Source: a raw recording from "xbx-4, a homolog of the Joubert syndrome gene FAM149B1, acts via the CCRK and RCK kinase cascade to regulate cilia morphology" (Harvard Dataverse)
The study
The authors filmed GFP-tagged XBX-4, the worm homolog of the Joubert syndrome protein FAM149B1, in sensory cilia of live wild-type worms and dyf-18 mutants (DYF-18 is the worm CCRK kinase). The deposit also holds kymographs and particle velocity measurements.

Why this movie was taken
It is one of many recordings of amphid, phasmid and AWA cilia collected for kymographs. All recordings were deposited, including those filed as not moving or discarded, so movement should not be assumed. This one shows the tail of a dyf-18 mutant at the phasmid cilia. Grey is XBX-4::GFP, expressed from the xbx-4 promoter (promoter and tag order inferred from the file name); dendrites and tissue autofluorescence may also appear. Single plane, one channel (488 nm), 0.133 µm per pixel, 232 frames 0.302 s apart, 0 to 69.8 s. Each frame averages 3 raw frames, blurring faster motion. Smoothed, fixed contrast with gamma 0.51; bright spots may clip; no bleach correction. Probably motion-aligned before deposit, so shifting black edges and whole-image jumps or rotations can be artefacts. No stimulus is recorded; age, immobilisation and body orientation are unknown.

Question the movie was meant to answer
Where is XBX-4::GFP in dyf-18 mutant phasmid cilia, and does any of it move along them, in which direction and how fast?

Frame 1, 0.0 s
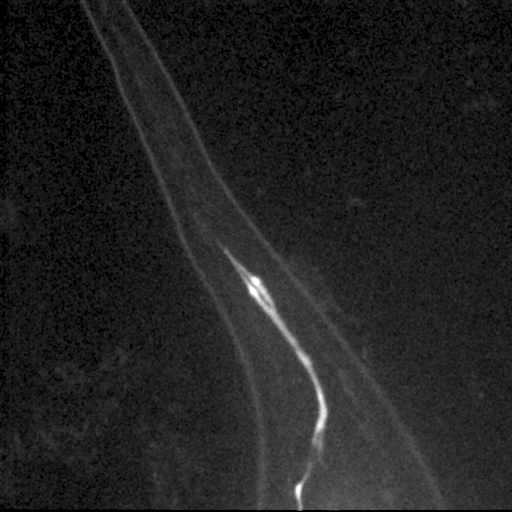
The tail of this worm holds a phasmid, a sense organ in which the dendrites of two neurons, PHA and PHB, run posteriorly and each end in a cilium that samples the outside world. In wild-type worms, kinesin-II and OSM-3 carry intraflagellar transport (IFT) trains outward from the ciliary base, and dynein returns them, at roughly 1 µm/s along the axoneme. DYF-18/CCRK is known to act upstream of the kinase DYF-5, and losing either lengthens cilia (PMC9391949). Genetics places XBX-4 as a regulator of DYF-18 (PMC9391949), so its own location need not depend on DYF-18. The movie asks where XBX-4 goes without that kinase, and whether it still moves along the cilium.

In this mutant, XBX-4::GFP reaches the sensory endings but is not confined to them. The dendrites carry strong signal as they run together through the tail, then separate just before two bright swellings about 1.3 µm apart. These are probably the PHA and PHB ciliary bases, where protein concentrates before entry. Beyond them, thinner, dimmer processes converge toward the tail tip, consistent with cilia containing XBX-4, dimmest at their ends. The bright spot about 30 µm farther anterior is under 1 µm wide with the process continuing past it, so it is more likely a dendritic varicosity than a cell body. Two wild-type recordings show the same arrangement of dendrite, bright base and tapering cilium, so nothing here is obviously mislocalised. A single frame cannot show whether the ciliary pool is moving.

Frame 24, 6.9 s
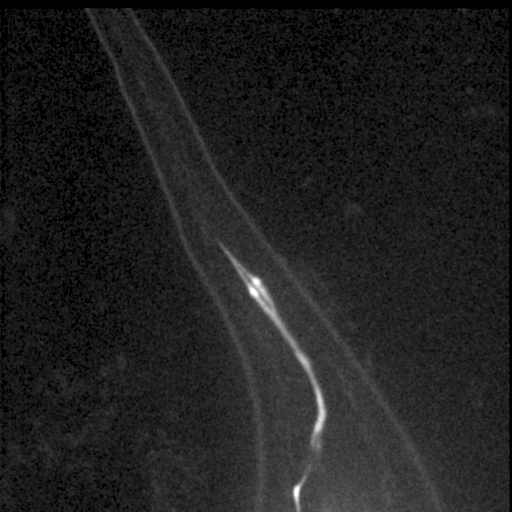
XBX-4::GFP stays in the same places over these seven seconds: dendrites, two presumed ciliary bases and weaker cilia beyond them. The bases and the dendritic bulges hold their positions, as expected of anchored structures or slowly exchanging pools rather than cargo in transit.

Brightness is less constant. The dendrite just before the bases loses about a quarter of its signal and the bases about a tenth or less, while the thin tip of the cilia becomes clearer from about 2.4 s. Real elongation is unlikely, because cilia are known to grow over minutes or longer. A small tilt, taking the dendrite out of the focal plane and bringing the tip in, explains both changes; the surroundings also slide relative to the cilia. Bleaching may add to the dimming. In one cilium a broad brighter stretch spreads distally, too diffusely to time well.

No distinct particle leaves the base for the tip at the roughly 1 µm/s of an IFT train, even from one frame to the next, so the clearer tip cannot be credited to trains arriving.

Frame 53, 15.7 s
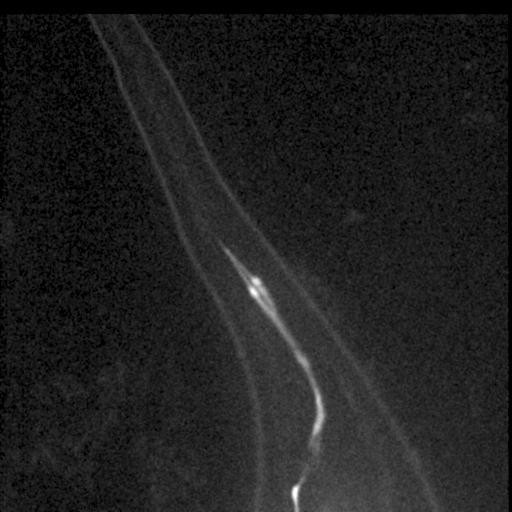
XBX-4::GFP remains in the same compartments for another nine seconds: the shared dendrite bundle, the two presumed ciliary bases and the cilia beyond them. The bases keep their spacing and stay the strongest signal near the cilia, which fits a retained pool at the ciliary entrance. That does not mean the molecules are static, because steady exchange would look the same.

The neurons dim unevenly. The dendrite near the bases loses about a third of its signal, the bases 15 to 20%, and the first few microns of the cilia also fade, whereas the cilia 5 to 6 µm past the bases do not. The thin tip beyond them weakens again without its end retreating, so nothing suggests shortening. Loss that spares the distal cilia suggests a tilt in depth, with bleaching contributing.

In one cilium the brighter stretch has moved out to about 5.5 µm by 15 s, while a second appears about 2 µm from the base. Two such stretches in one cilium are hard to get from a straight cilium crossing a single focal plane, so slow outward movement of XBX-4, near 0.25 µm/s, is possible. It is several times slower than normal IFT, and no faster particle can be followed in either direction.

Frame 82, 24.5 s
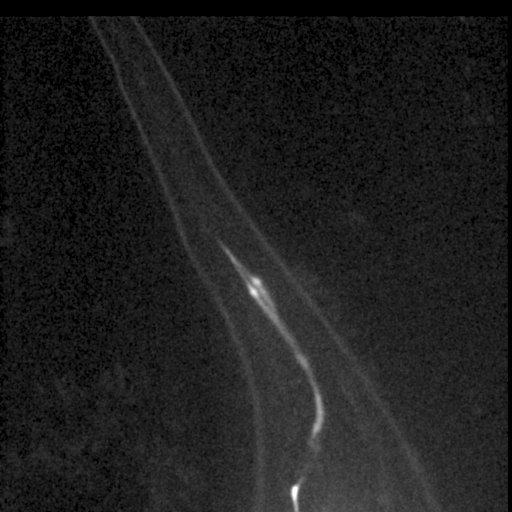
XBX-4::GFP keeps the same layout through these nine seconds, with dendrites, paired ciliary bases and thinner distal cilia all in place. The traceable ciliary tip stays about 8 to 9 µm from the bases, so nothing suggests that the cilia grow or shorten.

The two bases and the neighbouring dendrite lose another fifth or more of their signal, leaving the bases at little over half their starting brightness. The anterior varicosity stays bright and the distal cilia barely change, although clipping could hide a loss in the varicosity. Bleaching should affect all of these, so the middle of the neurons has probably drifted from the focal plane, with some bleaching as well. Net departure of XBX-4 from the bases is possible, but no matching gain appears elsewhere.

Within one cilium, a brighter stretch shifts steadily outward, from about 2 µm past the base to nearly 5 µm, at roughly 0.25 µm/s. This is directed over more distance than free spreading should give, so it may be XBX-4 carried slowly toward the tip. It could also be the in-focus part of a sloping cilium sliding outward as the worm drifts in depth. No particle moves at the roughly 1 µm/s of normal IFT in either direction.

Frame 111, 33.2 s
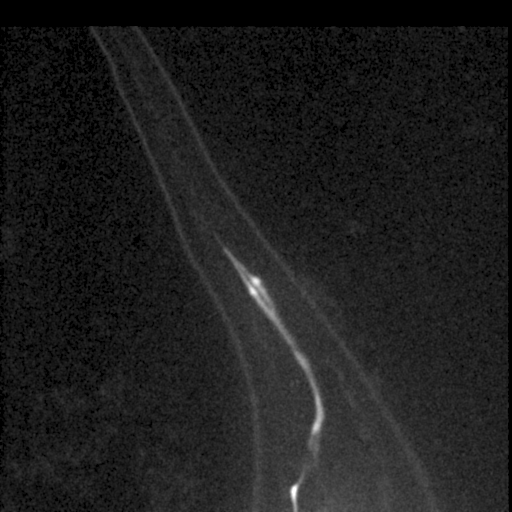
XBX-4::GFP stays in the same dendrites, paired ciliary bases and distal cilia, but both bases, the nearby dendrite and the first few microns of the cilia brighten together by about 40% within a single 0.3 s frame at 29.9 s. No transport process could deliver protein to all these places at once, so this is a return toward the focal plane, by a sudden body shift or refocusing. The outermost cilia hardly change in the same step, which means they were already near focus and the neurons slope through depth. The bases recover only to about 70% of their first brightness, so defocus explains much of the earlier dimming, and bleaching may account for some of the rest.

The cilia show a brighter part about 6.5 µm long and a very faint thread continuing 2 to 2.5 µm toward the tail tip. The thread could be a thinner distal segment with less XBX-4, or one cilium reaching beyond the other, since the two phasmid cilia overlap distally (PMC5331336).

The slow brighter stretch seen in one cilium reaches about 5.5 µm past the base by 29 s, and another is visible 1.3 to 1.5 µm past the same base after the step. That timing fits a focus effect as well as a new batch of XBX-4. No particle crosses the cilium at normal IFT speed.

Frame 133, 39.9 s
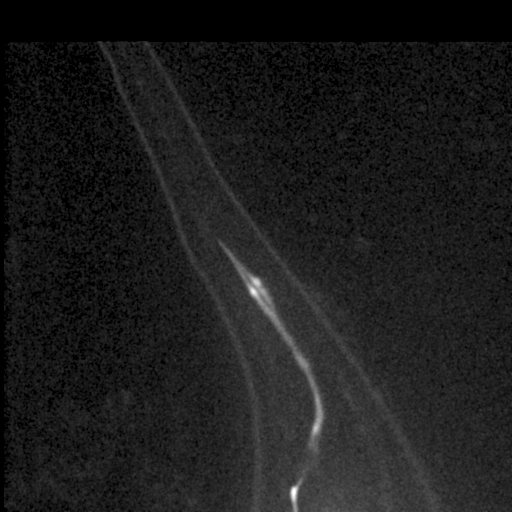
XBX-4::GFP keeps its places through these seven seconds, still filling the dendrites, the paired ciliary bases and the cilia beyond them. The bases hold their spacing, again fitting a retained pool at the ciliary entrance, though molecules could be exchanging within it.

The distal cilium brightens: its thin end thread rises by about half from 34 s and stays clear to the end of the interval, without reaching farther from the base. Meanwhile the base nearer the body wall loses about 15% and the other base only a few percent, and parts of the dendrite dim. A small tilt that brings the tip into focus and takes one base and the dendrite out is the simplest reading; growth is not needed.

In the other cilium, a brighter stretch moves outward continuously, from about 1.5 µm to nearly 3 µm past the base, at about 0.2 µm/s. It keeps its identity as it goes, which favours slow directed movement of XBX-4 over spreading by diffusion, although a sloping cilium drifting through focus could look similar. It would not have reached the tip in this time, so it does not explain the brighter thread. No particle runs between base and tip at normal IFT speed.

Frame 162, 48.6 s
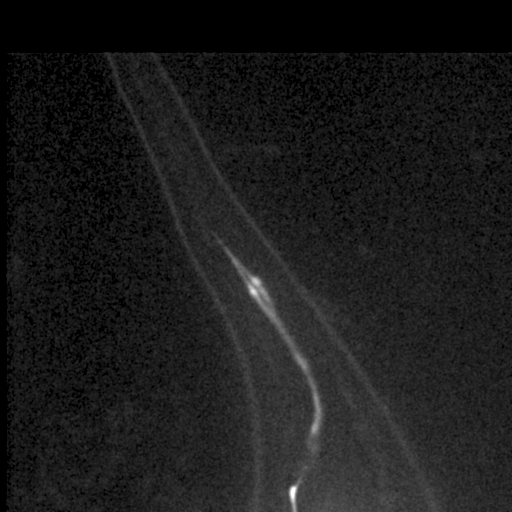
XBX-4::GFP keeps its compartments over these nine seconds, in the dendrites, the paired ciliary bases and the cilia beyond them. The bases hold their spacing and position on the dendrites, so nearly 50 s of recording now supports a persistent pool at the ciliary entrance, although individual molecules may still be exchanging.

The brighter stretch in one cilium continues outward on the same line, from nearly 3 µm to almost 5 µm past its base, still at about 0.2 µm/s. A single feature has now kept one direction and nearly one speed for over 15 s. Slow outward movement of XBX-4 without DYF-18 is therefore plausible, at about a fifth of ordinary IFT speed. The bases and dendrite are dimming again over the same period, as they did before 29.9 s, so a gradual sweep of the focal plane along a sloping cilium remains the main alternative.

The faint end thread weakens around 44 to 46 s and recovers by 48 s, with no steady advance, which argues against growth and suits a thin, XBX-4-poor distal end moving in and out of focus. No particle crosses from base to tip or back at normal IFT speed.

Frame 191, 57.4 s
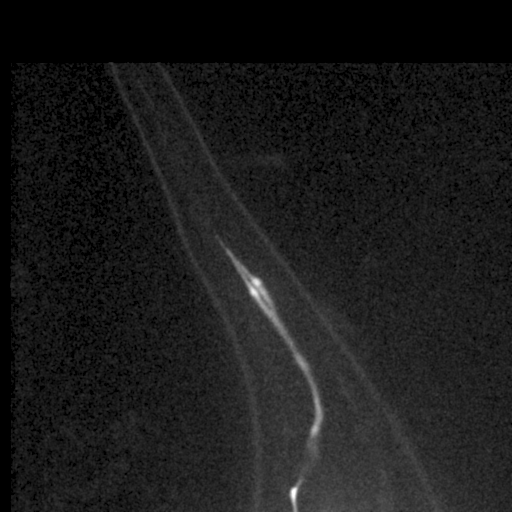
XBX-4::GFP stays in the dendrites, the two presumed ciliary bases and the tapering cilia, and the bases keep their spacing. The main change is a second sudden brightening: at about 52.5 s the bases, the nearby dendrite and the cilia all gain roughly 30 to 50% within two frames. As at 29.9 s, this is too fast and too widespread for protein delivery, and it must be the neurons returning toward focus. Brightness at the bases is therefore a poor measure of how much XBX-4 is held there, although their persistence for almost a minute is secure.

The slow brighter stretch in one cilium arrives about 5.5 µm past its base just as this happens, then can no longer be separated from the generally brighter distal cilium. In the cilium from the base nearer the body wall, another brighter stretch becomes visible about 2 µm past the base and creeps slightly outward. Slow movement of XBX-4 would produce this, but the step in focus makes its start hard to date.

The faint end thread stays traceable with its end at about the same distance, so the cilia neither grow nor shorten measurably. No particle travels outward or back at normal IFT speed.

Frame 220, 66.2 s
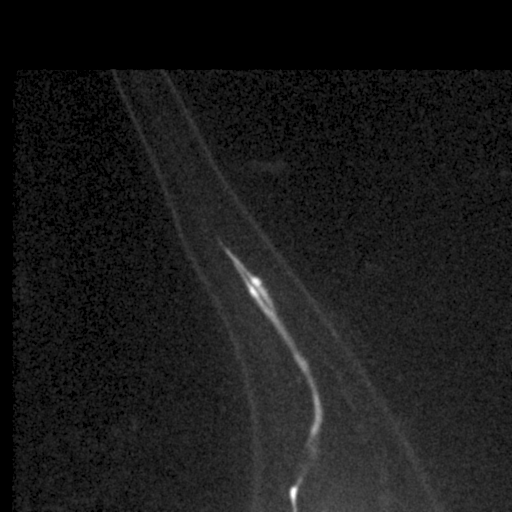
XBX-4::GFP shows its clearest change within a cilium in these nine seconds. In the cilium from the base nearer the body wall, a bright stretch moves outward from about 2.5 µm to nearly 4 µm past the base, at 0.15 to 0.2 µm/s, standing out from the dimmer axoneme on either side. Movement in one direction along a single cilium suits a batch of XBX-4 being carried slowly toward the tip, much slower than normal IFT.

A third sudden brightening at 60.4 s, about 20% at this base and more in the nearby dendrite, again marks a return toward focus. The bright stretch becomes more conspicuous then, but it does not jump back toward the base: it continues from about where it already was. This is evidence against a simple slide of the focal plane along the cilium, though tilt and depth could still combine to mimic movement.

The two bases keep their spacing, so without DYF-18 the pool at the ciliary entrance persists for at least 66 s, by retention or by balanced exchange. The faint end thread weakens around 60 s and partly recovers by 63 s, which fits focus better than shortening. No particle runs outward or back at normal IFT speed.

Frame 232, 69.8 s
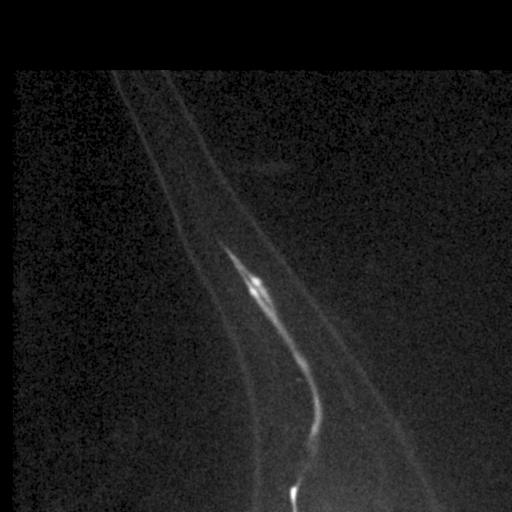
XBX-4::GFP ends the recording in the compartments where it began: dendrites, two presumed ciliary bases and tapering cilia. Over these last seconds the bases keep their spacing but dim by roughly 5 to 10%, as after the earlier returns to focus, and the visible ciliary tip holds its place. The bright stretch in the cilium nearer the body wall continues slowly outward to about 4 µm past its base and begins to merge with the distal signal.

A faint speck beside the dendrite, well anterior to the bases, is clearest in the last second or so. A weak spot has been at the same place since the first half minute, so it is probably a granule in neighbouring tissue, not a transport particle.

Across 70 s, XBX-4 occupies at least part of the phasmid cilia without DYF-18 and keeps a stable pool at their bases. No train is visible at ordinary IFT speed, although one recording of wild-type cilia shows XBX-4 moving outward at 0.6 to 1 µm/s when followed in the same way. What repeats here is slow outward movement of bright stretches at 0.15 to 0.25 µm/s. Whether it is transport or a focus effect needs imaging in depth, and one mutant worm cannot show that DYF-18 causes it.

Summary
The phasmid neurons PHA and PHB each extend a dendrite that ends in a sensory cilium. Cilia are built and maintained by IFT, known from other work to run at roughly 1 µm/s. DYF-18/CCRK acts upstream of the length-regulating kinase DYF-5, and XBX-4 regulates DYF-18 (PMC9391949). In this dyf-18 mutant, XBX-4::GFP fills the dendrites from 0 s, concentrates at two presumed ciliary bases about 1.3 µm apart and extends more weakly into cilia traceable for 8 to 9 µm. That pattern lasts to 69.8 s, so the pool at the ciliary entrance is either retained or replenished as fast as it leaves. The bases fall to about half their brightness by 29 s, then recover in sudden steps at 29.9, 52.5 and 60.4 s that also affect the dendrite. These are returns to focus, not deliveries of protein. Between them, brighter stretches within the cilia move slowly outward at 0.15 to 0.25 µm/s, most clearly from 31 to 52 s in one cilium and 60 to 70 s in the other. The faint end thread fluctuates without advancing, so there is no sign of growth. The bases end at about 70% and the dendrite just before them at about 40% of their starting signal, through bleaching, focus or both.

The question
Location is fairly clear: XBX-4::GFP is in the dendrites, strongest near the cilia at the two presumed bases, and in at least part of the cilia throughout. XBX-4 can therefore be present in cilia without DYF-18. Two wild-type recordings show the same layout; amounts cannot be compared between movies.

Movement is partly answered. Following every frame along both cilia, I find no outward trains at ordinary IFT speed. Trains leaving every few seconds and each adding a tenth of the cilium's brightness would have shown, but fainter or rarer ones could be missed. The same analysis finds outward movement at 0.6 to 1 µm/s in one wild-type recording, more weakly in a second, and at about 1 to 1.4 µm/s in another dyf-18 animal, so DYF-18 is not strictly required for fast movement. One cilium here gives a weak hint of inward movement near 1.2 µm/s, present in only part of the recording and not resolvable as particles; I would not rely on it. The visible motion is slow and outward, at 0.15 to 0.25 µm/s. It may be transport, or partly a sloping cilium drifting through focus.

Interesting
1. Bright stretches of XBX-4 creep outward in both cilia. A second dyf-18 recording has similar slow bands and two wild-type recordings do not, but four animals are too few to blame the mutation. For transport: the stretch seen from about 57 s keeps its course through the focus step at 60.4 s, and two stretches share one cilium near 14 s. Against: focus is drifting, and one stretch appears just after the step at 29.9 s. I am confident that the stretches move and have low to moderate confidence that protein does. Fast z-stacks, or an evenly distributed axoneme marker in a second channel, would decide.

2. The two bases change in relative brightness: the one nearer the body wall is about 12% weaker than the other at 39.9 s and 11% stronger at 69.8 s. The ratio falls as focus drifts and rises after each return to focus, so tilt is the likely cause; separate exchange of XBX-4 at each base is possible. Volumetric imaging with a base marker, plus FRAP of one base, would test it.

3. XBX-4 drops by about half some 6.5 µm past the bases, leaving a thin thread for another 2 to 2.5 µm. XBX-4 may be scarcer where axonemal doublets give way to singlets, one cilium may end before the other, or the tip may bend out of focus, as is common in phasmids (PMC5331336). Confidence in any one cause is low. Labelling PHA and PHB separately with a tubulin marker would separate these.

